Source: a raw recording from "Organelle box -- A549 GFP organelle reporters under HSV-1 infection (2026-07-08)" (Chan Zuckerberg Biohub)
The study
Live A549 human lung adenocarcinoma cells, each well carrying one GFP-tagged organelle marker, are left uninfected or given mCherry-tagged herpes simplex virus 1 (HSV-1) at MOI 3 and imaged every 3 h on a spinning-disk confocal. For this marker there are 32 infected fields (wells B1, C1) and 18 uninfected fields (A1, D1).

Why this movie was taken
It is one infected field of a systematic collection pairing organelle reporters with label-free images; it was not chosen for what it shows and may be uneventful. Top left: GFP-SEC61B, an endoplasmic reticulum marker (maximum projection, perhaps not the cells' whole depth). Top right: label-free phase, reconstructed from brightfield, one plane. Bottom left: the virus's mCherry, which fills infected cells, one plane. Bottom right: Hoechst (DNA), one plane. Seven frames, at 0, 3, 6, 9, 12, 15 and 18 h after virus was added; 0.351 µm per pixel. Fluorescence has fixed contrast, gamma 0.7, and may saturate; bleaching, drift and focus are uncorrected. Cells can move, divide or detach unseen between frames.

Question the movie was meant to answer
Over 18 h after virus addition, do the endoplasmic reticulum marker, cell shape, viral mCherry and nuclear DNA stain change, and if so when and in which cells?

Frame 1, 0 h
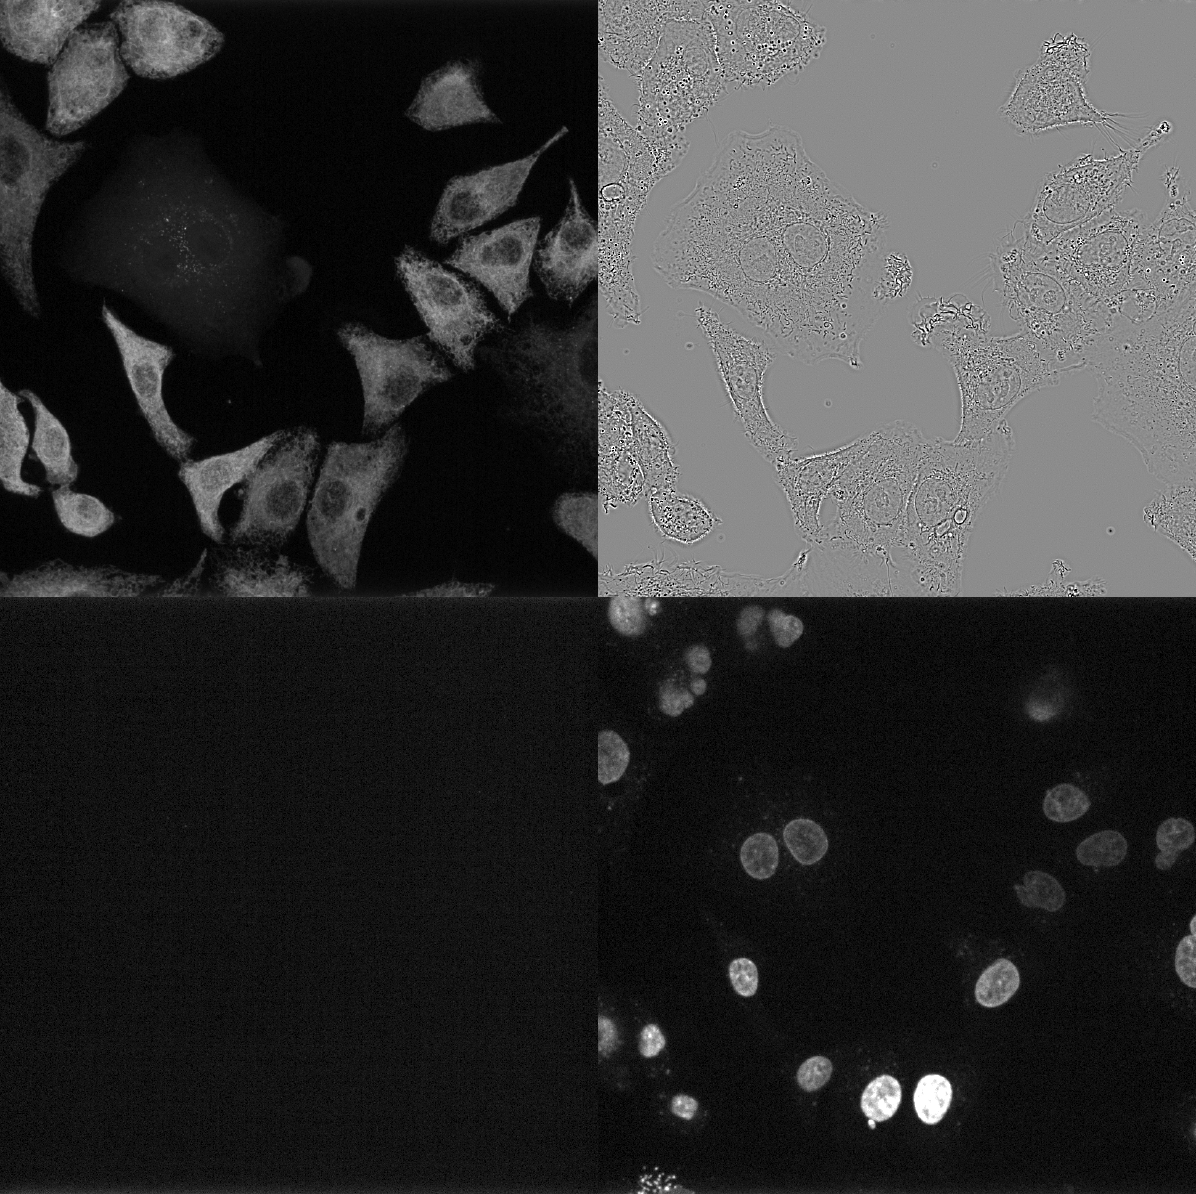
These A549 lung carcinoma cells carry GFP on SEC61B, a tail-anchored subunit of the translocon through which new secretory and membrane proteins enter the endoplasmic reticulum (ER). HSV-1 depends on this system. From other work, its capsids travel along microtubules to nuclear pores and release DNA into the nucleus, where genes switch on in a cascade. Viral glycoproteins are then made at the ER, new capsids bud through the nuclear envelope, which is continuous with it, and replication compartments push host chromatin aside. The mCherry reports viral gene expression, not entry.

At 0 h the cells look uninfected by that measure: mCherry is at background everywhere, as expected before reporter protein can be made. Most cells are spread and adherent, some with thin tails, and their ER fills the cytoplasm around darker nuclei, breaking into a lacy network at thin edges. Most nuclei are smooth ovals with textured chromatin.

The population already varies. A large, flat binucleate cell has little SEC61B signal beyond scattered puncta, probably from low reporter expression. Several cells have lobed or fragmented nuclei, and two neighbours stain much more strongly with Hoechst, perhaps from greater DNA content or dye uptake. These traits precede viral expression, so they cannot later be credited to it.

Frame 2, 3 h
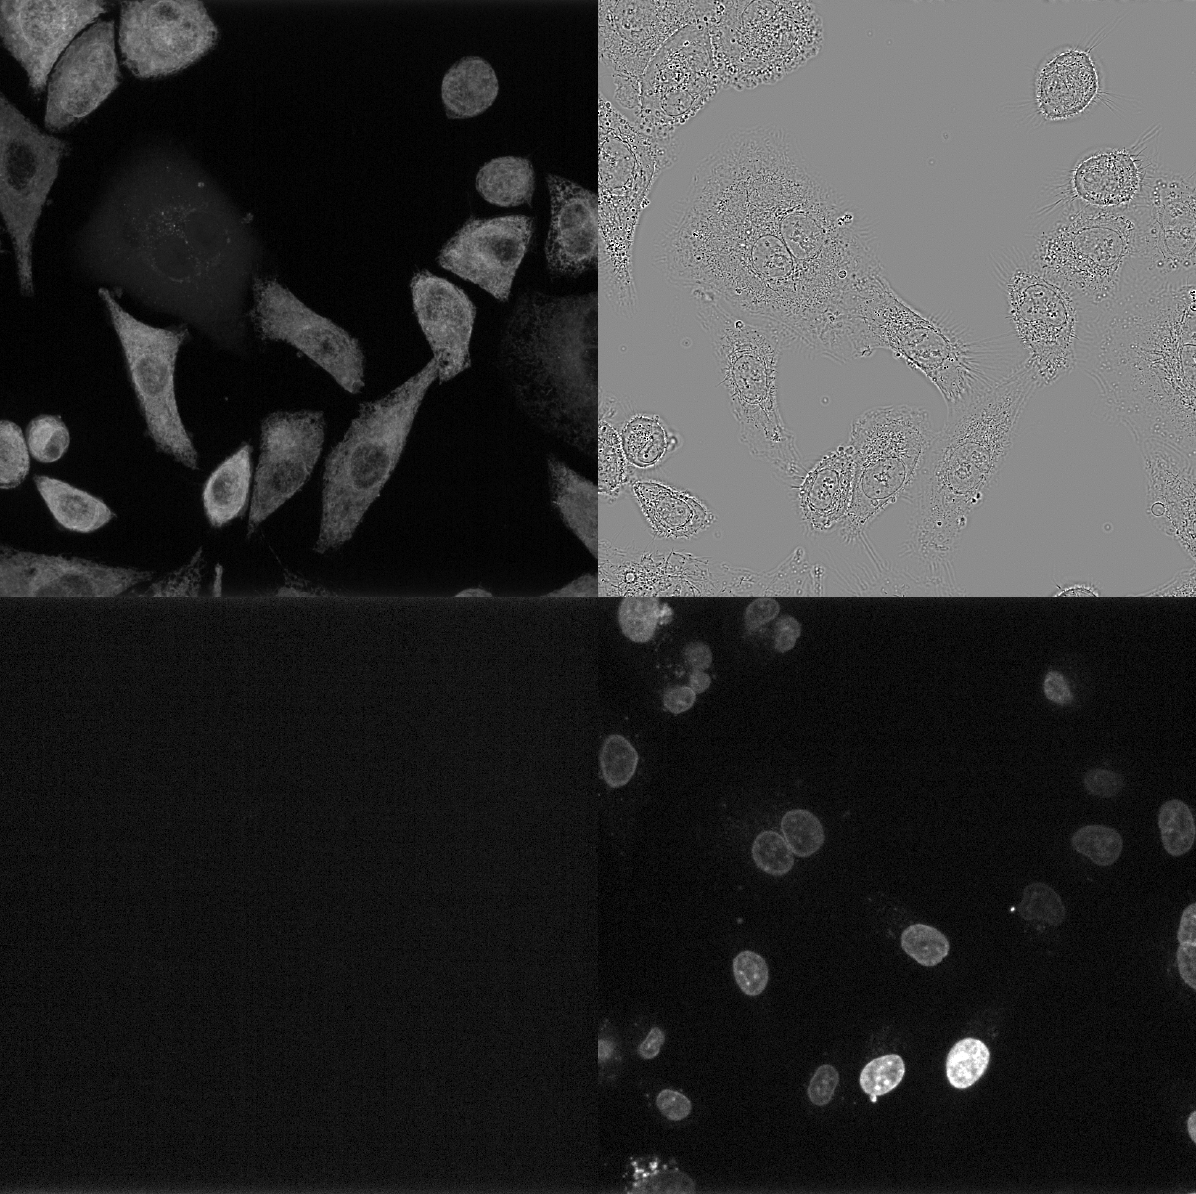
Some cells are pulling in their edges before any viral reporter is detectable. The isolated cell toward the upper right has gone from triangular to round, and its tailed neighbour has withdrawn the tail; phase shows fine fibres around both, probably retraction fibres left at old adhesions. Their nuclei remain oval and uncondensed, which argues against mitotic rounding. Cell cover in this field falls slightly, from about 42 to 38%, whereas in three uninfected fields it grows over the same 3 h. Ordinary motility is therefore a weak explanation; incoming virus, its first proteins or something in the inoculum are likelier, but the movie cannot separate these.

Other cells still spread and crawl: one has moved up to the large binucleate cell, and one of the two Hoechst-bright cells has stretched out to a neighbour. The binucleate cell has narrowed and its two nuclei now touch.

mCherry stays at background, which does not exclude incoming genomes or early viral transcription. SEC61B still fills the cytoplasm, with its network compacted where cells round. Several nuclei stain less strongly, but none shows clear chromatin margination, and nuclei in uninfected fields dim too, so this is probably bleaching or dye loss.

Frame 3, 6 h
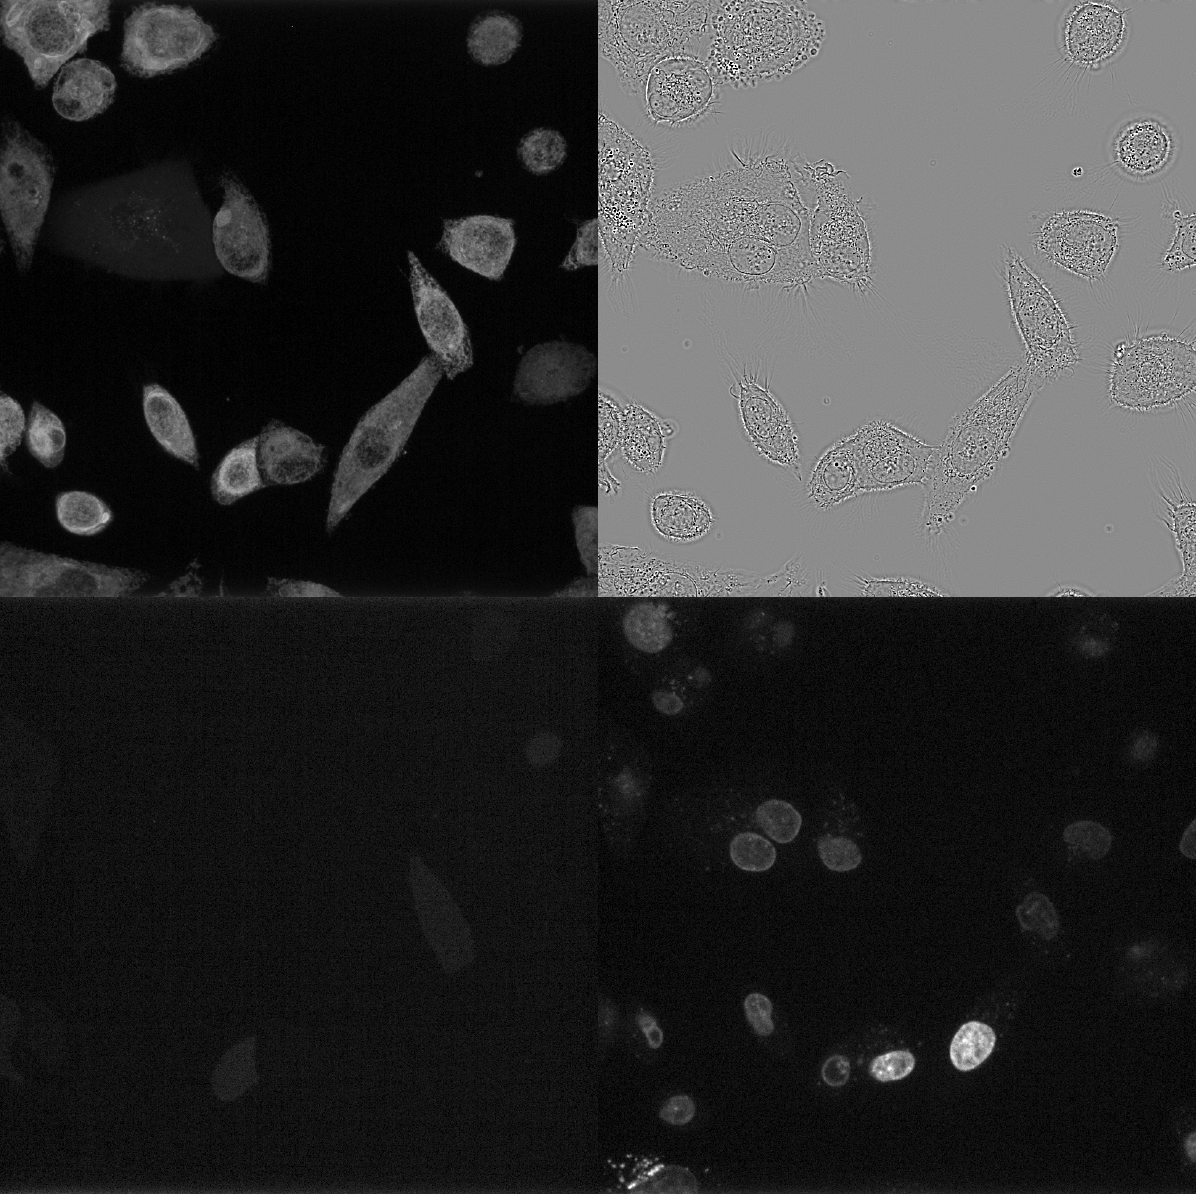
Viral gene expression has become detectable in a minority of cells. Faint mCherry fills the small SEC61B-bright cell beside one Hoechst-bright neighbour, the spindle-shaped cell touching the other, and the lower of the two cells that rounded by 3 h, with weaker traces elsewhere. That cell's signal makes an early viral cause of its rounding more plausible, without proving it.

In the small positive cell, Hoechst now outlines the nuclear rim around a dim interior with one bright spot, probably because expanding replication compartments are pushing chromatin outward. The spindle cell's nucleus is also dim and irregular, but it was already dim at 3 h. SEC61B still surrounds these nuclei, and the spindle cell's network looks more open at its ends.

Retraction is the wider change and outruns reporter expression: cell cover drops from about 38 to 28% of the field in these 3 h, while uninfected fields go on filling in. A large flat cell at the right and a long cell left of centre have contracted without clear mCherry, perhaps because infection is still below detection. The binucleate cell stays spread, mCherry-negative and smooth-nucleated.

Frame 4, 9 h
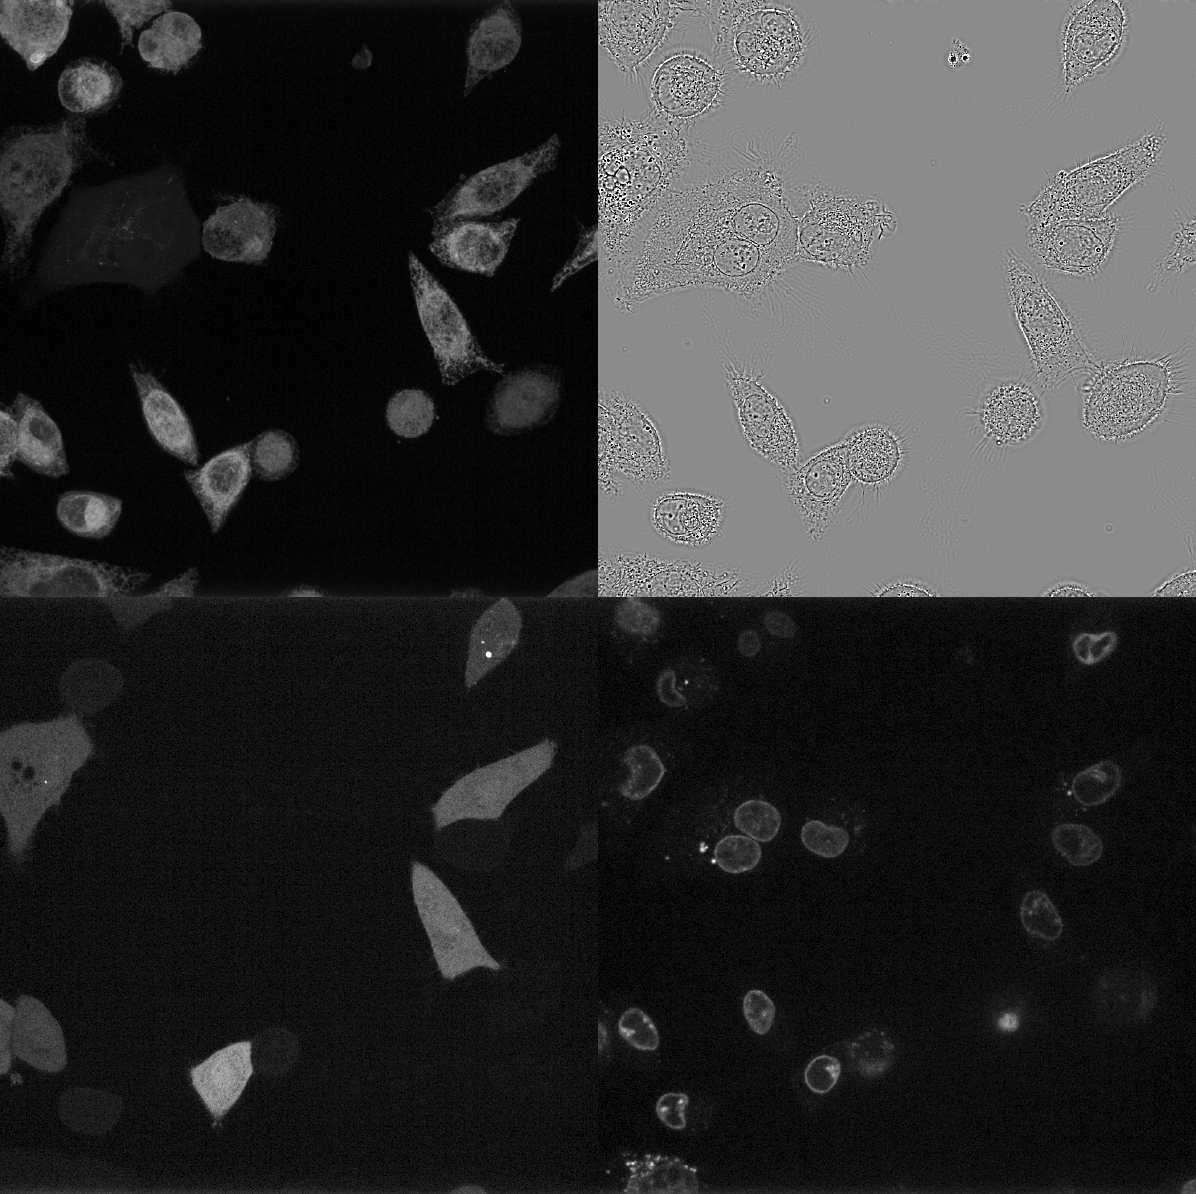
Viral gene expression has risen sharply and spread to more cells. The small SEC61B-bright cell, the spindle cell and the formerly tailed upper-right cell, all faint at 6 h, now make abundant mCherry; the top-right cell, the large left cell and a pair at the left edge, only traces before, follow, and weak signal appears in several others. Uneven timing probably reflects differences in genome dose and cell state; in other work, onset varies by more than 3 h between cells infected together (PMC5671993). The top-right cell also carries bright mCherry puncta, probably aggregates or vesicles.

Nuclear remodelling is now general among expressing cells: in at least eight, Hoechst forms a bright rim with clumps around a dim interior, including two rounded cells with barely detectable reporter. Uninfected nuclei do not do this, so it is consistent with expanding replication compartments.

Rounding is not a one-way viral effect. The top-right cell and, if I track it correctly, the formerly tailed cell have elongated again while mCherry climbs in both. Conversely, both Hoechst-bright cells have rounded with little or no mCherry.

SEC61B still forms lacy networks in strongly positive cells, but two weakly positive rounded cells pack ER beside indented nuclei. The binucleate cell remains spread and mCherry-negative.

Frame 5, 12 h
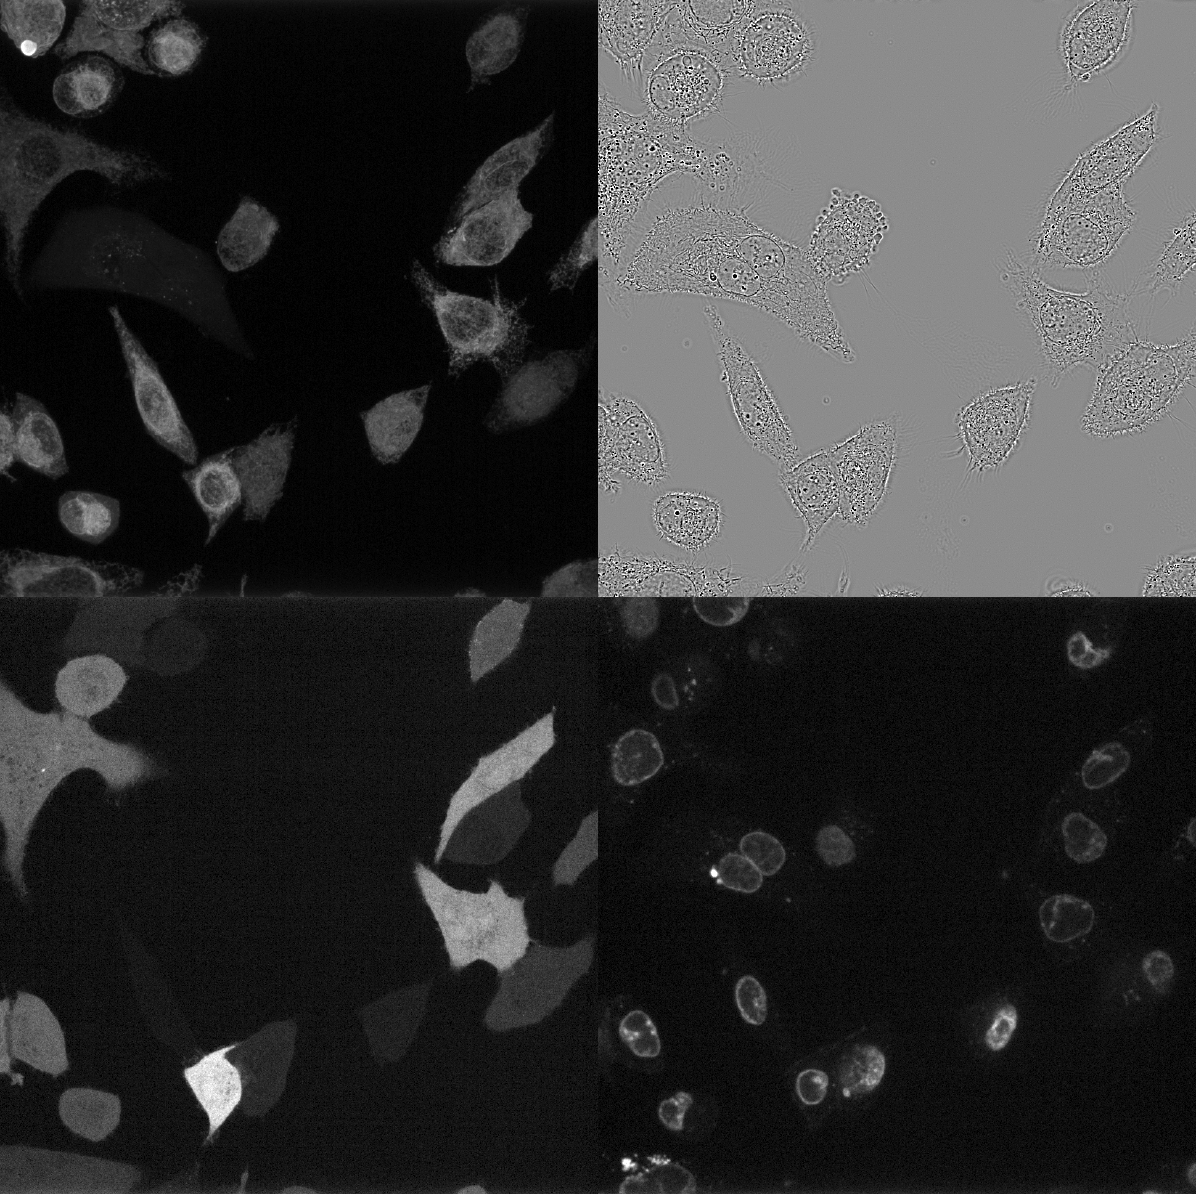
Viral expression keeps deepening in the cells that started early and reaches late starters. The small SEC61B-bright cell now has near-saturated mCherry, the round cell at the upper left has gone from weak to strong, and the large cell at the right and both Hoechst-bright cells show weaker signal. The long cell left of centre is only just detectable, yet its chromatin already lines the nuclear rim. Differing genome doses or host responses could explain the stagger; spread from early cells is possible but unproven.

Infection has not simply collapsed cell shape, although cell cover stays near 29%, well below its starting value. Both Hoechst-bright cells have respread as mCherry appears, the large left cell has extended a broad arm, and the former spindle has widened into a polygon. Its nucleus has grown from about 215 to 290 µm² with Hoechst at the rim, consistent with growing replication compartments. SEC61B is concentrated around this nucleus and the small cell's, with lacy ER outside. In a weakly positive cell at the top left, SEC61B spots also lie within the outline of a marginated nucleus in projection. The network is redistributing rather than vanishing.

The binucleate cell stays mCherry-negative and has stretched into a long tail. Its neighbour, also negative, has blebs around much of its edge, suggesting cortical contraction or stress without detectable viral expression.

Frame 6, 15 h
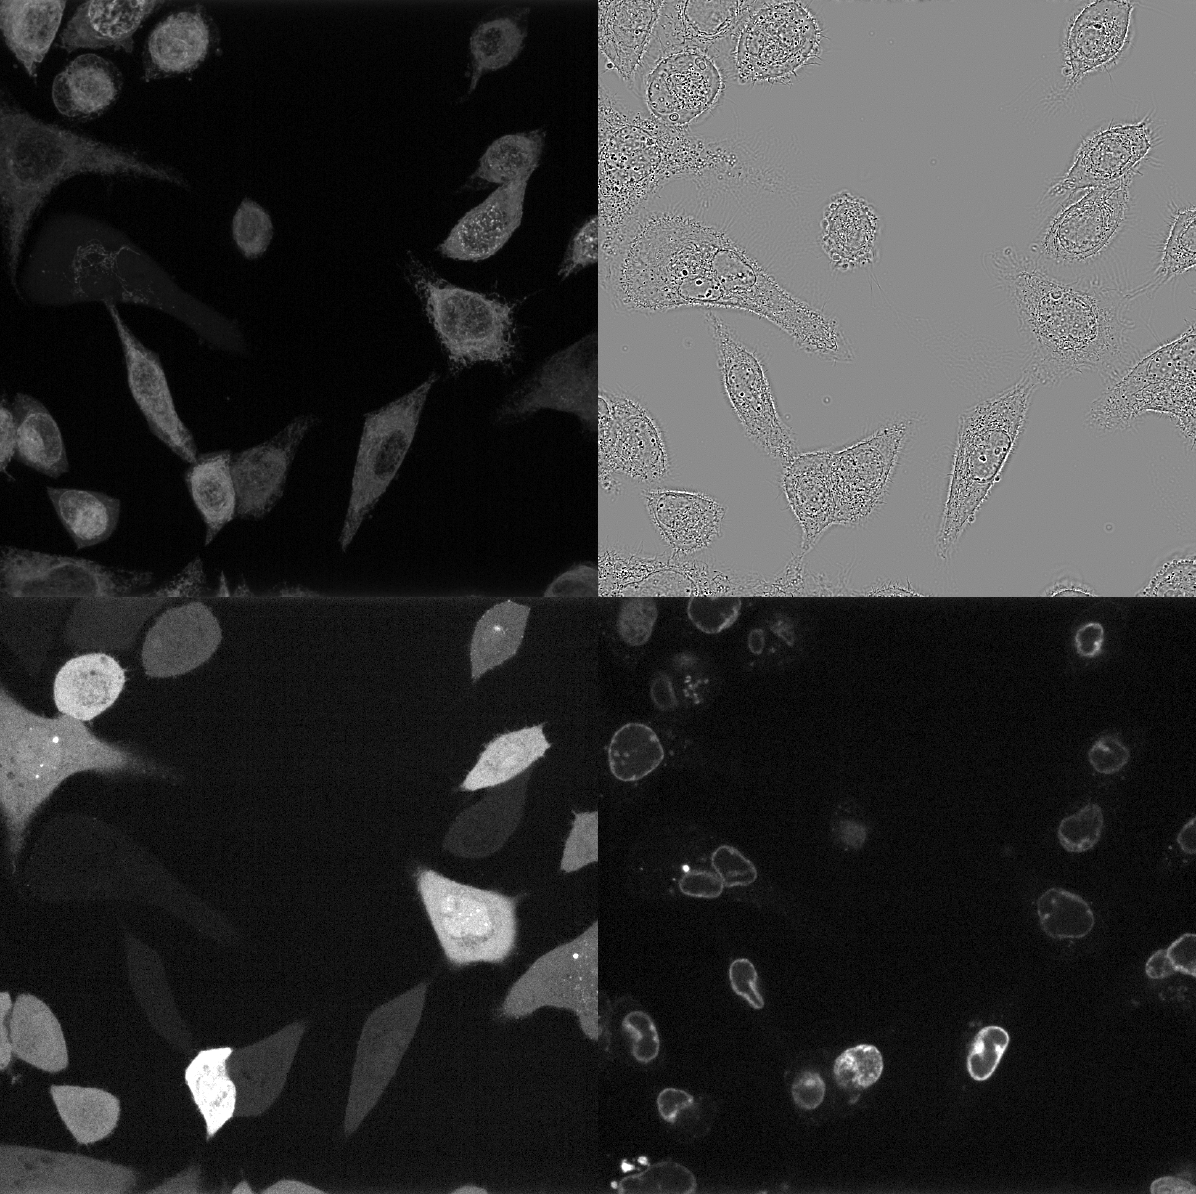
The ER marker now changes conspicuously around several infected nuclei. In the weakly mCherry-positive cell below the strongly positive upper-right cell, SEC61B forms a coarse honeycomb of bright spots across the nucleus, inside its Hoechst rim; a right-edge cell and a top-left cell look similar. Nuclei in uninfected fields show no such pattern, so remodelled nuclear-envelope or ER membrane is likely, though a projection cannot tell folds inside the nucleus from membrane above or below it. From other work, HSV-1 egress proteins cause lamin-positive protrusions into the nucleus (PMC12548478).

Viral expression is also reaching the holdouts. The binucleate cell shows its first faint mCherry; its nuclei have become narrower and less regular, with chromatin at the rim, and its SEC61B-channel puncta trace lines beside them, perhaps reorganised ER. A late start could reflect low genome dose or secondary infection.

In the former spindle cell, mCherry is now about a third brighter over the nucleus than around it, with bright patches that may be replication compartments retaining the reporter or a viral fusion protein. mCherry puncta become prominent in the large right cell and persist in the large left and top-right cells.

Shape still does not follow reporter level: one Hoechst-bright cell stretches into a spindle as its chromatin rim sharpens, while the strongly positive upper-right cell shortens. The blebbing, mCherry-negative cell has shrunk from about 350 to 200 µm² and left its neighbour; death is possible, but its nucleus is too blurred to judge.

